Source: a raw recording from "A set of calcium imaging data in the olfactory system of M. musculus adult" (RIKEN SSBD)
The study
In vivo two-photon GCaMP imaging of the adult mouse olfactory system, from sensory neurons to mitral/tufted cells, comparing activity during nasal airflow (natural breathing, artificial sniffing or continuous flow) and during odors at several dilutions.

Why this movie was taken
It is one trial of a series pairing valeraldehyde or benzaldehyde (1:100) with periodic or continuous airflow; here valeraldehyde with periodic airflow, one artificial sniff per 0.6 s (odor, dilution and airflow inferred from file labels, sniff period also from the series' signals). It was not chosen for what it shows and may be uneventful. Filmed: mitral/tufted cells, inferred to be dendrites in glomeruli; GCaMP variant not recorded. Both panels show the same 509 x 24 µm strip, 0.66 µm per pixel. Top, gray: fluorescence, lightly smoothed. Bottom: dF/F against the 47-52 s mean, 4 µm blur, offset not subtracted: black no change, red +30%, yellow +80%, white +150% or more, blue -25%, cyan -50%. 207 frames, 0.106 s apart, each the mean of 3 scans, from 47.0 to 68.8 s of a 76 s recording. Odor onset is not recorded; about 54 s is inferred from other trials; offset unknown. No motion or bleaching correction, so drift can mimic dF/F changes.

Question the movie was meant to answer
Does fluorescence change along the strip during the trial, and if so where, when and in which direction, and does it follow the sniff cycle?

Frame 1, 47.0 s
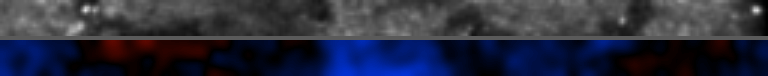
The strip probably crosses several glomeruli of the olfactory bulb, where mitral and tufted cells spread their apical dendritic tufts. Patches of GCaMP-labelled neuropil are separated by darker gaps, probably periglomerular cell bodies, vessels or unlabelled tissue. In the mouse, each glomerulus collects axons from sensory neurons expressing one odorant receptor. Their glutamate depolarizes the tufts, calcium enters, and GCaMP brightens, while periglomerular and granule cell inhibition limits or suppresses the output. Airflow alone can drive this pathway, since many sensory neurons also respond to mechanical pressure, so the trial asks how valeraldehyde adds to, or overrides, a rhythm set by one artificial sniff every 0.6 s.

No odor is expected yet, and the dendrites rest at moderate fluorescence. One patch near mid-strip, about 80 µm wide and so glomerulus-sized, sits about 15% below its own 47-52 s mean, while the other patches stay within about 7% of theirs. Because that mean comes from the same pre-odor period, this patch must be brighter at other moments, so its tufts are probably caught in a calcium trough of sniff-driven or spontaneous activity. Tissue movement could contribute, but the dip is deepest in one patch, which favours local activity; whether it cycles is not yet known.

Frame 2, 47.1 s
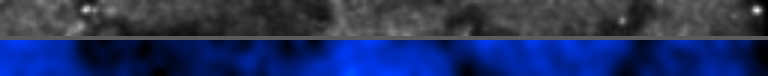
The fall in fluorescence is no longer local: within 0.1 s the other neuropil patches join the mid-strip one at roughly 12-20% below their 47-52 s means, while the mid-strip patch itself deepens only slightly, to about 20%. The dimmer stretch that was mildly above its mean in places slips to about 8% below, and the darker gaps between patches change least. The earlier argument that confinement to one patch favoured local activity is therefore weakened.

A shared airflow rhythm could do this: if many glomeruli are driven by the same sniff, their mitral/tufted tufts would lose calcium together between inputs as pumps clear it, with the mid-strip glomerulus closest to its trough first. However, a simultaneous drop of about 10% in one step also fits a small shift in focus, which would dim labelled neuropil in many places at once. Recovery and repetition near 0.6 s would favour sniff coupling, although movement locked to breathing or airflow could also repeat.

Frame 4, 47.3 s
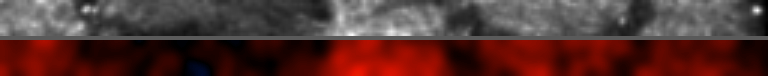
The mitral/tufted tufts now refill with calcium, and the mid-strip glomerulus leads. Within 0.1 s of the trough its GCaMP signal climbs from about 20% below its mean to about 7% above it, while its neighbours are still 4-7% below theirs. By 47.3 s they have followed to roughly 10-15% above, with the mid-strip patch highest at about 20%. The dimmer stretch beside it barely passes zero.

This staggered order argues against a single focus shift, which should brighten all patches together; the brightest puncta also hold their place and brightness, so the earlier suspicion of movement weakens, though small axial motion remains possible. A burst of receptor-neuron input is the likely driver, fast enough to outpace calcium clearance. With odor probably still seconds away, airflow itself, perhaps through mechanosensitive sensory neurons, is a plausible trigger. Differing latencies could reflect each glomerulus's receptor type or local inhibition. One rise does not yet establish the 0.6 s rhythm.

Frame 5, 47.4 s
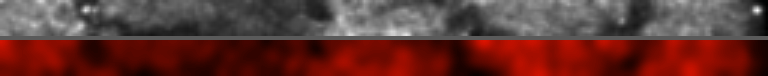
The glomeruli are now in different phases of what looks like one shared calcium rise. The mid-strip glomerulus, which troughed and climbed first, has begun to decline, from about 20% to roughly 15% above its mean. Meanwhile the patches on the side away from the dimmer stretch keep rising to about 20%, and that stretch itself finally lifts to about 10%.

Opposite changes in adjacent patches are hard to get from one uniform focus shift, so local differences in tuft calcium gain support, although uneven tissue movement could still contribute. The early glomerulus probably receives its receptor-neuron input sooner in the airflow cycle, and its calcium is already being cleared, perhaps with periglomerular inhibition cutting its drive short. The later patches may have slower or weaker input. Its drop is only a few percent over one frame, so a continued fall is needed to confirm the decline, and the next trough, to test the 0.6 s period.

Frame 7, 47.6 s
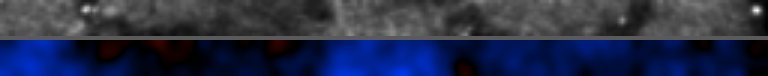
The mitral/tufted tufts empty of calcium again, and in nearly the same order as they filled. The mid-strip glomerulus falls from about 16% above its mean, through zero, to about 15% below by 47.6 s, confirming its decline. The patch at the far end of the dimmer stretch keeps pace, while those on the other side of mid-strip lag, still 6-10% up when mid-strip reaches zero, then falling to 6-8% below. The dimmer stretch holds its modest rise and ends near zero.

This resembles the pattern at 47.0 s, with mid-strip lowest and its neighbours following, so one cycle lasts about 0.6 s, the sniff period. Airflow-timed receptor input probably lapses between sniffs, perhaps helped by inhibition, while pumps clear calcium. The fall is fast for GCaMP, so airflow-locked movement could contribute, but bright puncta stay steady beside dimming neuropil, which argues against a focus shift. More cycles are needed to establish the rhythm.

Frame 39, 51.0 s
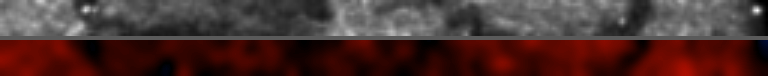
The mitral/tufted tufts are still cycling at the artificial-sniff period, with no sustained gain or loss of calcium, so airflow alone seems to hold a steady rhythm before the expected odor. After several more cycles, the tufts again swing from roughly 15-25% below their means to 10-20% above, and each full cycle takes 0.60 s. In a companion trial with continuous airflow this rhythm is nearly absent, which supports the sniffs as its pacemaker.

The order also persists. The mid-strip glomerulus refills first, passing its mean while its neighbours are still below theirs. The patch beyond the dimmer stretch follows within a frame, about 0.04 s later on average, and reaches the deepest trough. The patches on the other side peak last, at 51.0 s, when mid-strip is already declining; the dimmer stretch swings least, by about 6-7% either way.

Refilling of the mid-strip tufts takes about two frames and emptying three or more, which fits a brief receptor-neuron volley followed by slower calcium clearance. Such stable latencies probably reflect each glomerulus's input and inhibition, although uneven airflow-locked movement could still contribute.

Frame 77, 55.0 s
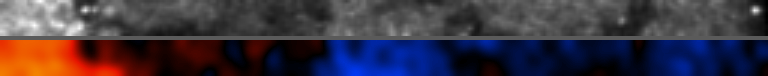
One glomerulus now breaks from the shared rhythm, probably because valeraldehyde has reached its sensory neurons. Until about 54.8 s the mitral/tufted tufts cycled much as before. Then the patch at the far end of the dimmer stretch jumps from slightly below its mean to about 47% above it in 0.1 s, roughly twice its previous sniff peak. The surge is strongest in that patch, spills weakly into the adjoining stretch, and also lifts the elongated bright structure on its border. The puncta shift sideways by only about 0.7 µm at 54.8 s, far too little to explain a patch-sized surge, so new receptor-neuron input is likelier.

The mid-strip glomerulus does the opposite. It led every earlier refill, yet about one sniff period after its last rise it is still about 15% below its mean, creeping up from a trough of about 22%, as deep as any before. Its airflow drive may be suppressed by periglomerular or other lateral inhibition, or by the odor acting on its receptors. A mere delay is also possible, and the next sniffs should separate these.

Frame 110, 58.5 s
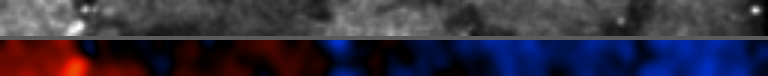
Valeraldehyde first raised calcium along the whole map, and only then did the response narrow to one strong sniff-locked glomerulus. On the first odor sniff the far-end tufts reached about 78% and the mid-strip glomerulus skipped its peak. On the second, near 55.7-55.8 s, every patch surged: far-end to about 97%, the dimmer stretch and the patch next to mid-strip to 42-44%, and mid-strip and the farthest patch to 30-34%. These rises shrank over the next two or three seconds, so the odor probably recruits broad input that adapts or is curbed by inhibition.

By 58.1 s the far-end tufts climb in two frames from about 8% to 76% above their mean and return to about 10% by 58.4 s. Their troughs no longer dip below the mean, so calcium probably does not clear fully between odor-laden sniffs. The dimmer stretch peaks at 15-20% about 0.1 s later.

The mid-strip glomerulus now stays within roughly 6% of its mean. Its weak peaks no longer lead but come with or after those of the far end, so it was delayed as well as weakened. Peaks and troughs are both flattened, which fits mistimed or weakened input better than inhibition that only cuts peaks. The patch next to it still swings by about 10% either way, while the farthest one barely reaches its mean and peaks about 0.15 s after the far end. Such patch-specific timing argues against shared movement.

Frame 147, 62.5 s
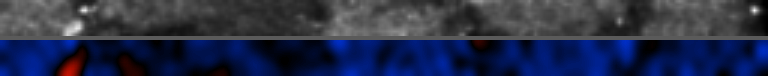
The odor response has ended: after a tenth surge near 60.5 s, the far-end glomerulus lost its large odor-driven peaks by about 60.9 s, and the airflow rhythm returned at a lower calcium level. Its mitral/tufted tufts now peak within about 4% of their pre-odor mean and sink to about 25% below it. That is as deep as the deepest pre-odor trough, so it is chiefly the peaks and the cycle mean that have fallen. The mid-strip glomerulus regains its modulation on the first sniff without surges, rising to about 17% at 61.1 s and 11% at 61.7 s, then swinging from about 20% below to its mean; it again refills first, with the far-end patch about 0.06 s behind.

Both reversals fit valeraldehyde clearing, which would remove the excitation and release the flattened patch, although receptor adaptation with odor still present is possible. The lower mean at the far end probably reflects adapted sensory neurons or lingering inhibition. Most other patches also sit lower and have weaker peaks, so bleaching or slight drift may share the blame. The bright structure bordering the far-end patch stays above its mean, fading over about two seconds while the tufts have already emptied; despite a sideways shift of about 0.7 µm near 60.8 s, this gradual decline looks like slowly clearing calcium in a separate cell or process.

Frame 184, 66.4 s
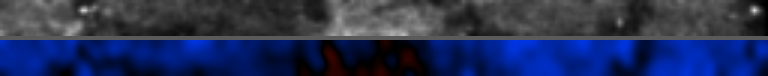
The glomeruli are back under airflow control in their pre-odor order, with calcium still cycling once per roughly 0.6 s sniff but from a lower baseline. The far-end tufts now peak at about 10% above their mean at 65.3 and 65.9 s, instead of merely reaching it, and still sink to 25-29% below. This partial recovery fits fading receptor-neuron adaptation or inhibition after valeraldehyde, and bleaching alone could not restore the peaks.

The mid-strip glomerulus again leads, climbing from about 14% below its mean to about 5% above by 65.8 s, then refilling to near its mean at 66.4 s while most neighbours remain 10-15% below. The far-end patch peaks a frame later, and the farthest patch on the other side holds a weak peak until 66.0 s, so the odor did not lastingly reorder their latencies. The patch next to mid-strip barely reaches its mean, so its recovery is incomplete, or drift or bleaching still lowers its baseline. The bordering bright structure has faded back to its pre-odor level although the tissue remains shifted, so fading calcium explains it better than reversed drift.

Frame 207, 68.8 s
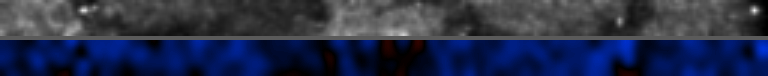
The mitral/tufted tufts continue their airflow rhythm, and the patch next to mid-strip has recovered slightly further. It now peaks about 6% above its mean at 68.4 s, a little higher than a few seconds earlier but still well short of its usual 15% before odor. Fading lateral inhibition or receptor-neuron adaptation would explain this better than irreversible bleaching, but the change is small.

The mid-strip glomerulus still leads: it is near its mean at 68.2 s, peaks about 4% above at 68.3 s, empties to roughly 24% below at 68.6 s, and is back near its mean at 68.8 s. That is one 0.6 s sniff period. The far-end tufts peak near 6% and bottom out a frame later, about 26% below, so their range stays lowered. The dimmer stretch and the farthest patch crest last, between 68.4 and 68.5 s, while mid-strip is already falling below its mean. This spread of phases again favours glomerulus-specific input and inhibition over shared movement.

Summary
Olfactory receptor neurons excite mitral/tufted tufts in each glomerulus; calcium enters and GCaMP brightens, while calcium clearance and local inhibition empty the tufts between inputs. From 47.0 to about 54.8 s, the glomeruli cycled roughly 15-22% either side of their means every 0.60 s, the sniff period, while the dimmer stretch swung by only 6-7%. The mid-strip glomerulus refilled first and the others followed within about 0.1 s, so airflow alone probably paces the map with local latencies.

From about 55.0 s, the far-end glomerulus surged with each sniff, probably because valeraldehyde reached its receptors. On the second odor sniff, at 55.7-55.8 s, the whole strip rose: far-end to about 97%, the other patches to 30-44%. The broad rise faded over two or three seconds, while the far-end surges continued, shrinking to about 69% by 60.5 s. Meanwhile the mid-strip glomerulus nearly stopped cycling and lost its lead, and the farthest patch on the other side peaked later and barely reached its mean.

By about 60.9 s the surges had ended. The far-end tufts then cycled around a mean about 12% lower, with peaks near their pre-odor mean and troughs of 25-29% below, while mid-strip modulation and its lead returned at once. Recovery was partial by 68.8 s.

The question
Yes, fluorescence changes along the strip, in both directions. The patches follow a 0.6 s cycle before the odor and after it. A brief increase covers the whole strip around 55.2-57 s; a large sustained one is confined mainly to the far-end glomerulus, with ten sniff-locked surges from 55.0 to about 60.8 s. From about 57 to 60.7 s the mid-strip rhythm falls to about a quarter of its former size. Afterward most patches sit about 10% lower.

The movie answers where, when and in which direction clearly, but the causes only partly. Odor onset and sniff times are not recorded, so coupling is inferred from the period. Companion trials of the series help: with continuous airflow the pre-odor rhythm is nearly absent, and a second trial with valeraldehyde and periodic airflow repeats the broad rise, the far-end surges and the mid-strip loss. Sideways shifts of about 0.7 µm near 54.8 and 60.8 s bracket the odor response; they are far smaller than a glomerulus, but focus change and bleaching may still contribute to small changes and low late baselines.

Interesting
First, the far-end surges shrink over about ten sniffs, and their troughs fall from well above the mean toward it, while the strip-wide rise fades faster. Receptor-neuron adaptation, growing inhibition or falling odor concentration could explain this. After longer odor exposure, glomerular habituation has been traced to the sensory neurons (PMC4585128). The decline is clear, the cause unknown here. Imaging receptor axons and tufts together, with a photoionization detector tracking odor, would separate them.

Second, the mid-strip glomerulus leads the airflow cycle yet loses its modulation during odor. Lateral inhibition or an odor effect at its receptors could do this, but in the continuous-airflow trial the same odor raises this patch by 15-30%, so it probably also receives odor drive, perhaps badly timed against its airflow drive. In other mouse recordings, suppressed mitral/tufted signals nearly always came with suppressed glutamate input, giving little evidence for lateral inhibition (PMC8059884). I am confident of the loss, not of the mechanism. Glutamate imaging on its tufts, with sniff timing varied against odor timing, would test this.

Third, the far-end mean stays about 10% low 8 s after the surges end, although the peaks partly recover. The same sag follows valeraldehyde in the two companion trials, whereas this patch sits above its mean after benzaldehyde with periodic airflow and near it after benzaldehyde with continuous airflow. Bleaching alone is therefore unlikely, and lasting adaptation or inhibition is plausible. Odor-free trials of equal length, with a calcium-insensitive reference fluorophore, would decide.

